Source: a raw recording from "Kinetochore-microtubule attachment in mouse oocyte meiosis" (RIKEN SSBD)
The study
The authors ask how the stability of kinetochore-microtubule attachments is regulated in space and time during meiosis I in mouse oocytes, looking at Aurora B/C kinases and the phosphatase PP2A.

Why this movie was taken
It is one recording of a set in which oocytes express one PP2A regulatory subunit (B55, B56 or PR72) fused to three mEGFPs, apparently to compare where the subunits localise. This one is B56, according to the folder name. No drug or other treatment is stated. Left panel: confocal fluorescence, green for the B56 fusion and magenta for H2B-mCherry (chromosomes), a maximum projection of 17 planes 1.5 µm apart, so depth is lost. Right panel: transmitted light, middle plane only. Field 30 µm, 0.068 µm per pixel in the raw data. 66 frames about 15 min apart, 0 to 976 min; the stage at the first frame is not recorded. Two frames are missing and black. Whole-field jumps are probably the microscope re-centring on the chromosomes. Images are smoothed, gamma 0.8, with fixed contrast per channel for this movie alone, so weak signal may be mostly background; bleaching is uncorrected. The recording was not selected for what it shows.

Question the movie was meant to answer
Where is the B56 fusion in the oocyte over the recording, and does its distribution or intensity relative to the chromosomes change with time?

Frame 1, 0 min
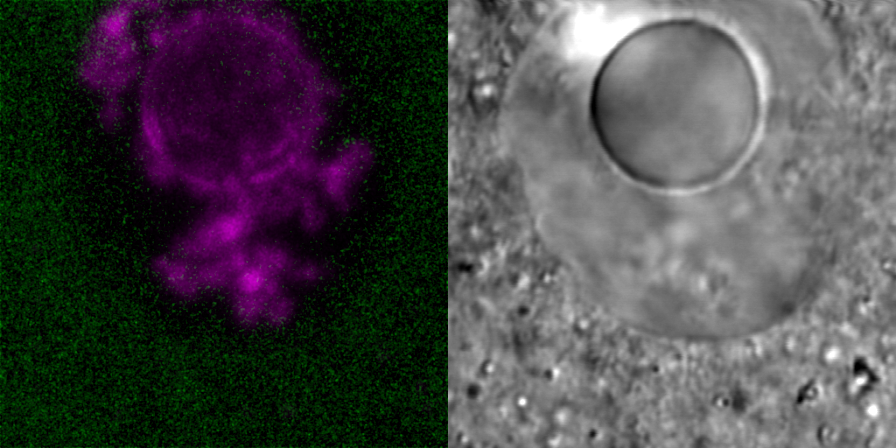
This fully grown mouse oocyte is still arrested in prophase of meiosis I. Its nucleus, the germinal vesicle, is intact: transmitted light shows a smooth nuclear boundary against granular cytoplasm, enclosing one large, round nucleolus. H2B-mCherry shows chromatin wrapped around the nucleolus and gathered in clumps nearby, not yet resolved into separate bivalents. A chromatin ring like this is typical of oocytes competent to resume meiosis.

In mouse oocytes generally, Cdk1 activation breaks down the nuclear envelope, the chromosomes condense, and a spindle without centrosomes assembles around them. Over several hours, kinetochores trade unstable microtubule contacts for stable ones before homologues separate and a polar body forms. Aurora B/C phosphorylate kinetochore proteins and weaken attachments; PP2A opposes them. B56 subunits help direct PP2A to its substrates, in other work including centromeres and kinetochores through shugoshin and BubR1, so the recording asks when and where B56 meets the chromosomes.

For now, B56 signal is faint and grainy in the cytoplasm and weaker still over the nucleus, with no foci on chromatin. That suggests the fusion is largely kept out of the nucleus, although at this level cytoplasmic autofluorescence could contribute. Envelope breakdown would give cytoplasmic B56 access to the chromosomes.

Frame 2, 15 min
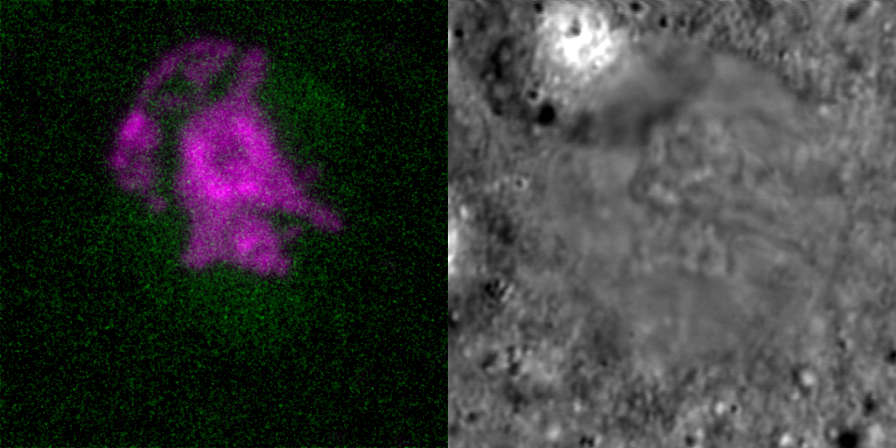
The oocyte has resumed meiosis: its germinal vesicle broke down between these two frames. The smooth nuclear boundary and the round nucleolus have both gone, leaving a pale zone that the granular cytoplasm has not yet filled. Cdk1 probably drives both changes, by phosphorylating lamins and nuclear pore proteins and by shutting down nucleolar transcription and assembly. The chromatin ring has lost its nucleolar core and closed into a brighter, more compact mass with arms still trailing, consistent with condensation and gathering, though individual bivalents are not resolved.

B56 has reversed its distribution. The whole former nuclear area, nearly empty before, now carries roughly two to three times the signal of the surrounding cytoplasm, spread evenly around and over the chromosomes. This supports the earlier idea that the envelope kept the fusion out. Two other B56 oocytes also show an excess early after breakdown, so it is not peculiar to this cell. Soluble protein filling an organelle-poor space could explain it; so could brief retention on nuclear components. No distinct B56 foci mark the chromosomes, so access has come before any visible kinetochore or centromere enrichment.

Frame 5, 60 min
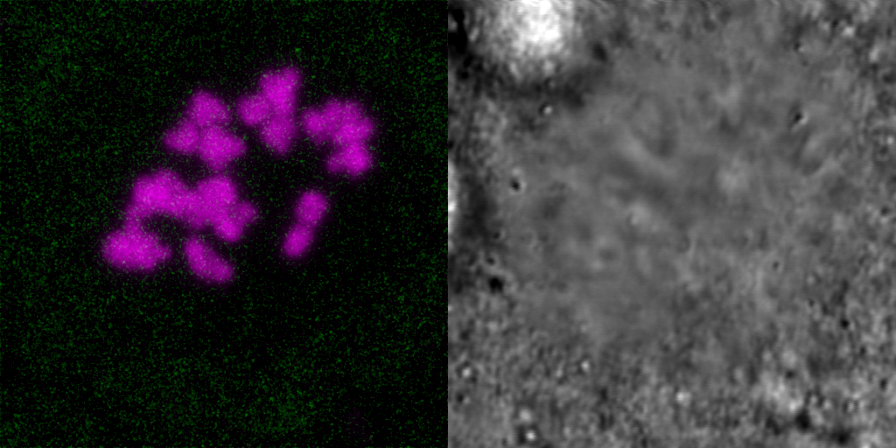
The oocyte has entered early prometaphase, turning its tangled chromatin into separate, compact chromosome bodies. This happened in two steps. By 30 min the trailing arms had been drawn into one tight clump. By 60 min the clump had opened into smooth-edged, lobed groups and a few single bodies, probably bivalents, scattered around a chromatin-poor centre. Condensin-driven compaction probably resolves them. Growing microtubules probably push them apart, since in other mouse oocytes chromosomes move to the surface of an early microtubule ball before forming a belt. The spindle is unlabelled here, so that is inference.

B56 lost its excess around the chromosomes by 30 min. At 60 min the signal there is slightly lower than in the outer cytoplasm, although the organelle-poor zone persists. This weakens the earlier space-filling explanation, which predicts a lasting excess. Scattered specks over chromatin look like noise, so kinetochore or centromere recruitment is still not detectable.

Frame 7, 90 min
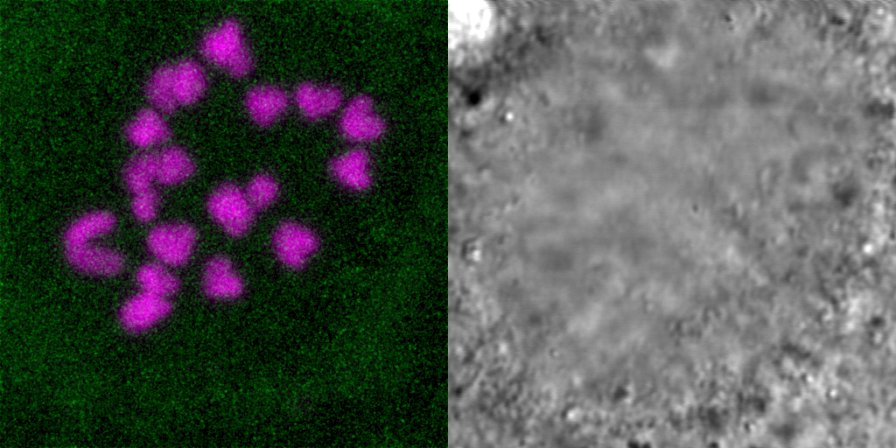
The oocyte is resolving its chromosome clumps into separate bivalents and spreading them outward, as expected of prometaphase before a metaphase plate forms. Groups had loosened by 75 min, though one lobed cluster persisted. By 90 min most bodies stand apart, roughly 17 to 19 with some overlap, close to the 20 bivalents of a mouse oocyte. They form a wider, irregular ring about 21 µm across, with a few inside it. Continued condensation and outward pushing by a growing microtubule mass probably explain this, and the enlarged organelle-poor zone fits, but the spindle is unseen. The C-shaped body at the edge is probably a large bivalent bent around a chiasma, or two overlapping.

Diffuse B56 signal rises mainly between 75 and 90 min, and remains stronger in outer cytoplasm than among the chromosomes. Newly translated fusion could explain it, as could altered detection or imaging depth. B56 still forms no convincing foci on bivalents, so any kinetochore or centromere pool remains below detection.

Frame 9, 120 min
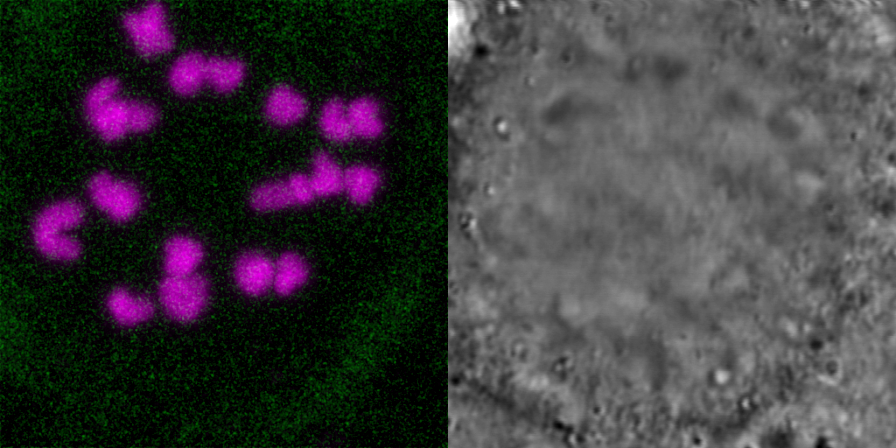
The oocyte is still in prometaphase, clearing bivalents from the middle of its chromosome group. Bodies that sat inside the ring at 90 min form an off-centre string by 105 min. By 120 min, a chain reaching inward from one side is the main intrusion into a largely empty centre. The ring has widened slightly, to about 23 µm, with no plate yet. Bivalents are probably being carried to the surface of the growing, unlabelled microtubule mass, where lateral contacts are expected to outnumber stable end-on attachments. The C-shaped body keeps its form throughout, favouring one bent bivalent over a chance overlap.

Diffuse B56 signal falls again around the bivalents by 120 min, so the rise at 90 min was transient and a detection or depth change now seems likelier than new translation. A faint arc persists in cytoplasm beyond the chromosomes, perhaps fusion or autofluorescence in organelle-rich cytoplasm. Bivalents still carry no convincing B56 foci, so kinetochore or centromere enrichment remains undetected.

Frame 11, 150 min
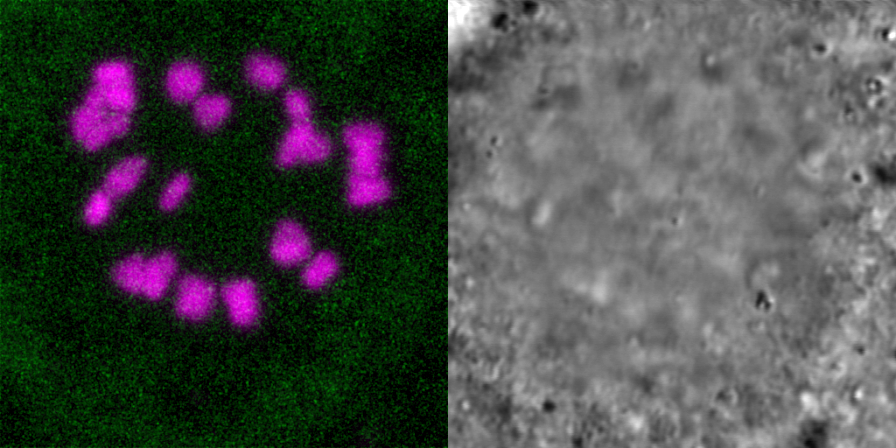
The oocyte is still in prometaphase, with its bivalents gathering into a cleaner, slightly tighter ring. The inward chain folded into a compact group at the ring's side by 135 min. At 150 min the middle is nearly empty, with one small, elongated body just inside the ring. The ring has shrunk from about 23 to 21 µm, less than its bivalents have rearranged. Lateral sliding over the unlabelled microtubule mass probably explains this, and in other mouse oocytes such a belt precedes the metaphase plate. A changed viewing angle could also narrow the projected ring.

The C-shaped body is no longer recognisable from 135 min. A bent bivalent turning edge-on could explain this, but the loss weakens the case against overlap.

Diffuse B56 signal rises modestly inside and outside the ring, much as it did at 90 min, so it does not show redistribution. Bivalents still carry no convincing B56 foci, leaving kinetochore or centromere recruitment undetected.

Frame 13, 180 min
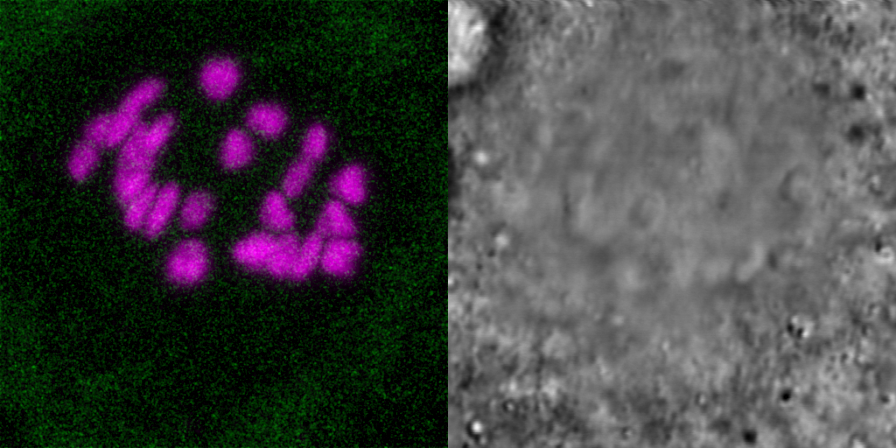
The oocyte is still in prometaphase, but its bivalents are turning to face a common direction, the first sign here that the microtubule mass is probably becoming bipolar. At 165 min many bivalents on one side have become rods in chains. By 180 min rods on both sides of the ring lie roughly parallel, across the long direction of the group, which has narrowed from about 19 to 16 µm in height. Poleward pulling on homologues held together by chiasmata could orient and stretch them this way. A tilting belt could also expose their length and narrow the projection, and attachments are unlabelled. Several bivalents remain rounded or off to the side, so alignment is incomplete and no plate has formed.

Diffuse B56 signal falls around the bivalents by 180 min and stays a little higher in the outer cytoplasm, within its earlier fluctuations. Bivalents still show no convincing B56 foci, so the new orientation comes without detectable kinetochore or centromere enrichment.

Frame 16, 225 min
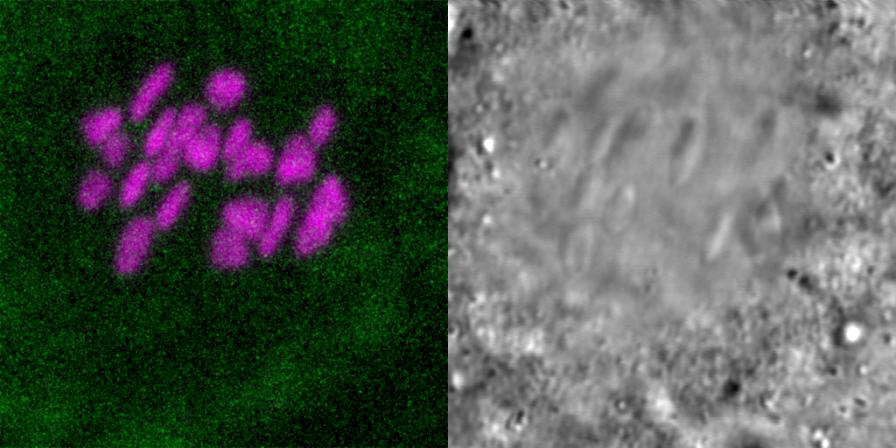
The oocyte is still in prometaphase, but its bivalents are lining up more uniformly, probably as the unlabelled spindle becomes bipolar. At 195 min the group is still spread around an open middle. By 210 min bivalents occupy the middle, so chromatin is distributed more tightly along the rods' shared axis, although the full length along that axis stays about 17–19 µm because outlying bivalents remain. More bivalents now appear as separate, nearly parallel rods, also visible in transmitted light within the organelle-poor zone.

Tension from opposing poles, resisted by chiasmata, would align them this way while bivalents begin to congress toward the equator. The belt may also have turned side-on, overlaying its near and far bivalents in the projection, so the filled middle alone does not prove congression. Bivalents remain staggered along the presumed spindle axis, several still rounded, so no plate has formed.

Diffuse B56 signal rises by 225 min, most clearly in outer cytoplasm and again within its fluctuations. Bivalents carry no convincing B56 foci, so better alignment has come without detectable recruitment.

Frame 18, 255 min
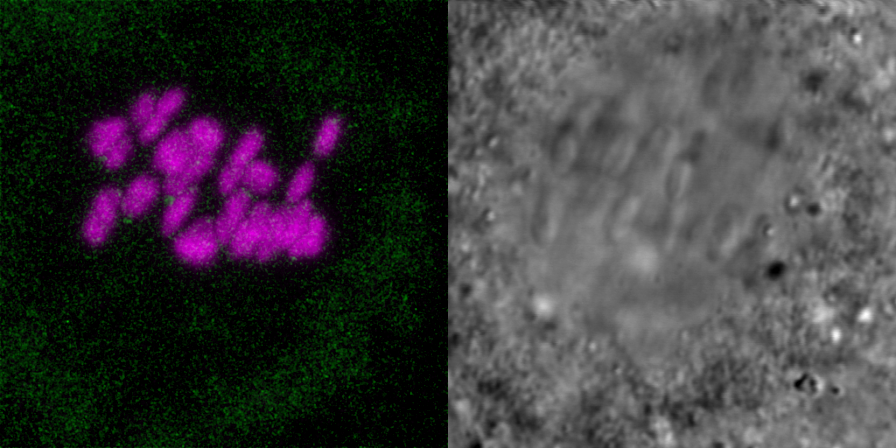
The oocyte is still in prometaphase, its bivalents drawing modestly closer to a common equator. Chromatin is more concentrated along the rods' shared axis, but outlying bivalents keep the full length near 16 µm, compared with 17 µm before, and several bivalents have crowded together on one side. Rods remain roughly parallel, and transmitted light shows organelle-poor cytoplasm extending beyond them on both sides, where the unlabelled spindle probably lies. Balanced poleward and pushing forces would gather bivalents this way, although rotation could also shorten the projection. The rods are still staggered, so there is no metaphase plate.

B56 now forms a few small patches beside bivalents, the first local accumulations to stand out from noise. The clearest lies at a rod's edge, with weaker ones near other bivalents. They could be early kinetochore or centromere recruitment, but most bivalents lack them and they are not paired at rod ends, so fusion aggregates or autofluorescent particles remain possible. Diffuse signal around the bivalents has fallen within its usual fluctuations, which makes faint patches easier to see.

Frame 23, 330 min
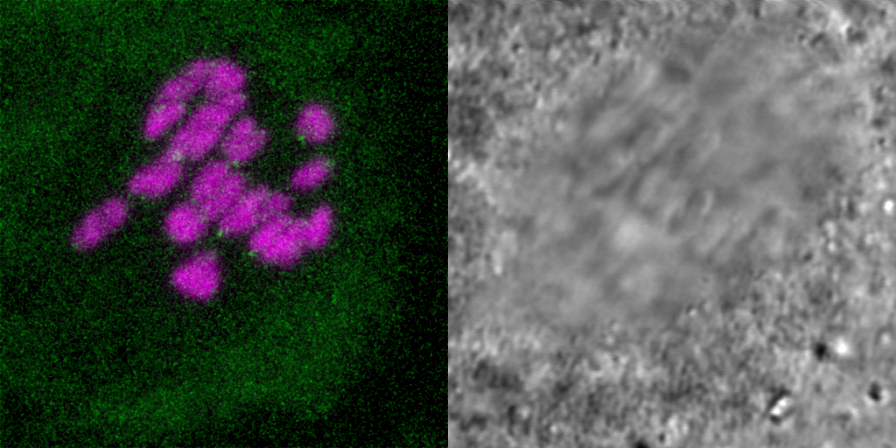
The oocyte is still in prometaphase, and its presumed spindle is turning while its bivalents fail to hold a common equator. The rods tilted together by roughly 10° by 300 min, when they formed the most orderly band yet, and by nearly 20° by 330 min. They are probably pulled from opposite poles. The organelle-poor zone now shows faint streaks along the same axis, possibly spindle fibres, though rotation of the whole oocyte could also turn the rods.

By 330 min several bivalents stand apart on both sides, and spread along the axis has grown from roughly 15 to 19 µm. The concentration at 255 min was therefore not lasting congression. Unstable attachments being released and remade could cause this scatter; changing tilt could contribute.

B56 foci on and beside bivalents become more numerous, from about five at 270–285 min to about ten at 330 min, where chance noise would give fewer than one. A patch beside a central rod is the brightest. They could be kinetochore or centromere pools, since they now lie on several bivalents, but pairing at rod ends is not resolved and aggregates remain possible. Diffuse B56 has risen too, yet chromosomes now carry slightly more signal than their immediate surroundings, an early sign of recruitment.

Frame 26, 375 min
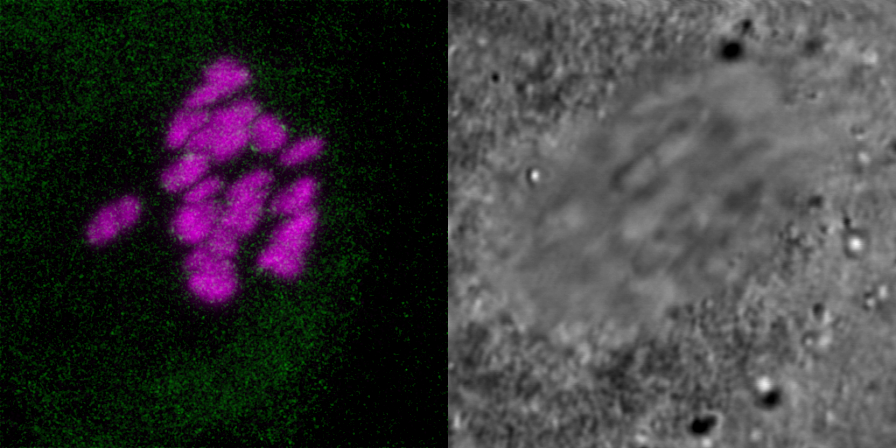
The oocyte is still in prometaphase, but its bivalents are regathering toward a common equator, partly reversing the scatter at 330 min. Spread along the rods' shared axis has fallen from about 19 to 16 µm, or 13 µm without one outlier. The solitary rounded body joined its neighbours by 360 min, and those on the opposite side drew in. The outlying rod stays parallel to the rest but still stands apart toward one presumed pole, perhaps because its attachments are unbalanced. Organelle-poor cytoplasm has become a clearer, elongated zone along the same axis, supporting a bipolar spindle, though this is unlabelled. Tilt could contribute to the narrowing, and there is still no plate.

B56 formed its clearest patch at 345 min, where two rods met end to end. That patch remains through 360 and 375 min, dimmer in absolute terms but still far above the fallen background. About a dozen foci now lie on or beside bivalents in each frame, several near rod tips. This spread over many chromosomes suits kinetochores or centromeres better than a single aggregate, although pairing is not resolved. Chromosome-associated signal also stays about a third above its surroundings at 360–375 min while diffuse B56 falls.

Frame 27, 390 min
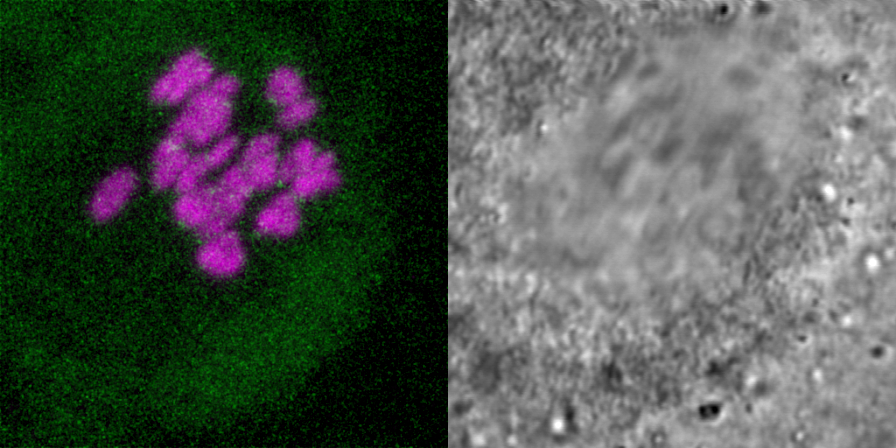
The oocyte is still in prometaphase, exchanging which bivalents stray from the equator rather than aligning them all. Relative to the group, a rounded bivalent and its smaller neighbour have separated toward one presumed pole, while a large bivalent at the group's edge has probably shifted the other way. Spread along the rods' axis therefore stays near 16 µm. The outlying rod has turned more upright, like several others, but has not rejoined. Attachments being released and remade could produce such opposing moves, although tilt could contribute.

Diffuse B56 signal rises throughout, most in an arc of granular cytoplasm around the organelle-poor zone. Organelle autofluorescence could contribute, since mitochondria surround the spindle in other mouse oocytes.

B56 keeps about ten foci on or beside bivalents, the brightest between neighbouring rod tips, and the chromosomes stay about a quarter brighter than their surroundings. The rounded bivalent has a fainter focus at the same edge as at 375 min. These could be kinetochore or centromere pools, probably helping to oppose Aurora B/C there, but sister pools facing opposite poles are not resolved and the movie does not report phosphatase activity.

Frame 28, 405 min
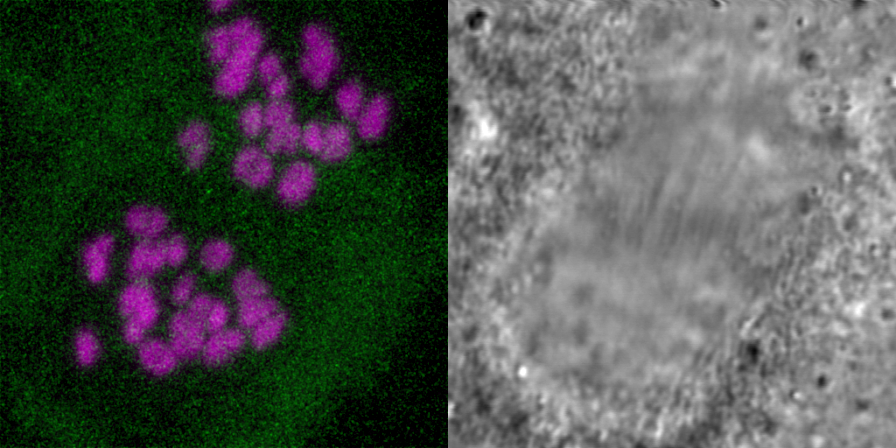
The oocyte has entered anaphase I: in under 15 minutes its bivalents have split into two groups of smaller, rounder bodies, probably homologues. The two groups hold similar amounts of chromatin, and their centres are roughly 15 µm apart along about the axis the rods shared, which strongly supports the bipolar spindle inferred earlier. Fine parallel fibres, probably spindle midzone microtubules, now streak the organelle-poor cytoplasm between the groups.

APC/C-activated separase presumably cleaved arm cohesin and released the chiasmata. No tight plate appeared by 390 min, so anaphase began either after rapid late alignment or without full alignment; this sampling cannot tell which. One body lies beside one group on the side facing the midzone, possibly lagging, but no chromatin bridges span the gap.

B56 has left its detectable sites on chromosomes: about ten foci at 390 min have become none, although the diffuse signal around the chromosomes is almost unchanged, so a general loss of detection is unlikely. In other work, shugoshin recruits PP2A-B56 to protect pericentromeric cohesin in meiosis I, and most Sgo2 is displaced from pericentromeres as oocytes leave meiosis I (PMC12436617). Loss of B56 here fits that, though B56 too dim to see may still protect cohesion. The midzone shows no clear B56 enrichment yet.

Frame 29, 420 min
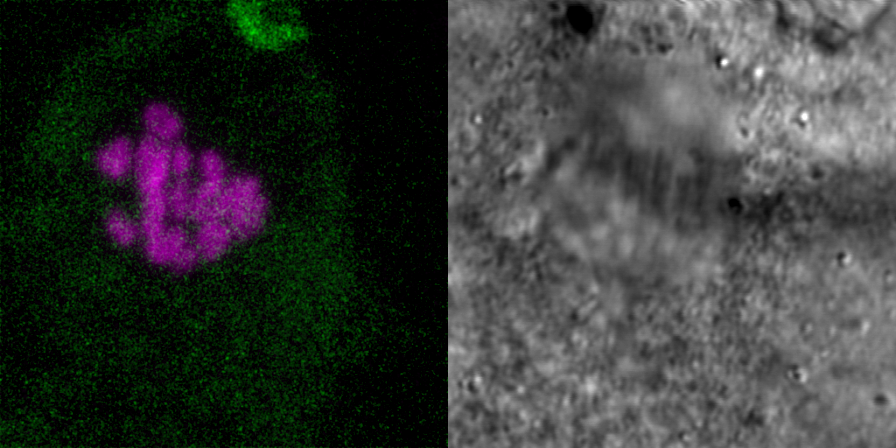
The oocyte is moving into late anaphase and probably starting cytokinesis, packing separated homologues closer together. Only one chromosome group is now in view, about 11–12 µm across, and many of its bodies merge into thick rows where most stood apart at 405 min. It carries slightly less than half of the chromatin seen at 405 min, so it is one set; the sister set has left the imaged volume as the microscope re-centred. Shortening kinetochore fibres would draw homologues together this way. Parallel fibres persist in the midzone, and a dark band now crosses them and runs on through the cytoplasm to one side, probably the ingressing furrow that will cut off the polar body.

Diffuse B56 has fallen around the chromosomes, and homologues carry no convincing foci. A very bright B56 crescent lies about 11 µm beyond the chromosome group, toward the side where the sister set had moved. In two other B56 oocytes a beaded B56 band appears in the spindle interzone as homologues separate, or condenses near the forming polar body. The crescent is therefore probably midzone or midbody B56 rather than debris, although here its formation was not seen. In somatic cells, PP2A-B56 acts with KIF4A at the anaphase central spindle (PMC7108865).

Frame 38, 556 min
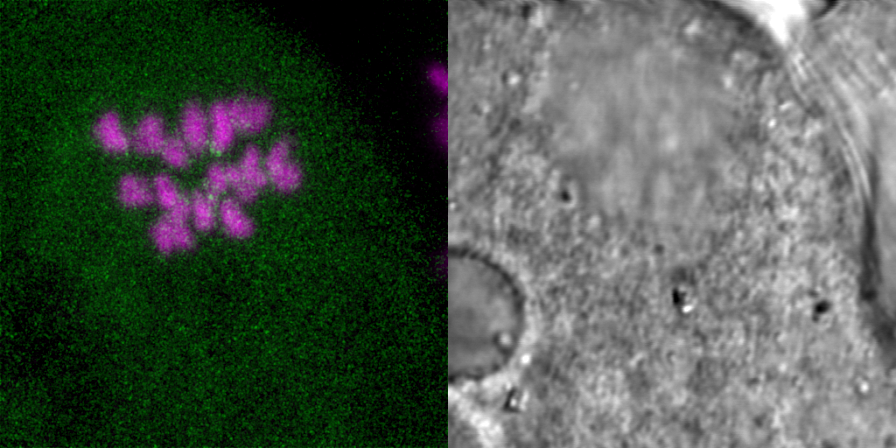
The oocyte has finished meiosis I and entered meiosis II without rebuilding a nucleus. By 450 min the retained homologues had packed into one mass, flattened into a bar by 480 min. From 465 min a second, dimmer H2B set appeared across a deepening boundary, then lay outside the oocyte margin: the first polar body's chromosomes.

The bar loosened by 496 min and by 511 min had broken into individual chromosomes, presumably sister-chromatid pairs, scattered about 19 µm wide. They regathered by 541 min and now form two rows of near-parallel bodies, about 14 by 11 µm, within a clear organelle-poor zone. Renewed Cdk1 activity and a reassembling spindle, unlabelled here, would explain this prometaphase II. There is no plate yet.

B56 over the chromosomes was no higher than its surroundings at 435–465 min, even though the chromatin was most compact then. It returned as the chromosomes came apart, reaching about a third above its surroundings from 526 min, with small specks on or between central chromosomes. Sgo2 is likewise displaced at meiosis I exit and recruited again toward metaphase II in other oocytes (PMC12436617). The bright B56 body, ring-like at 435 min and at the oocyte–polar body boundary from 496 to 541 min, is probably the midbody; mouse meiotic midbodies form a ring with a cap facing the polar body (PMC10654508).

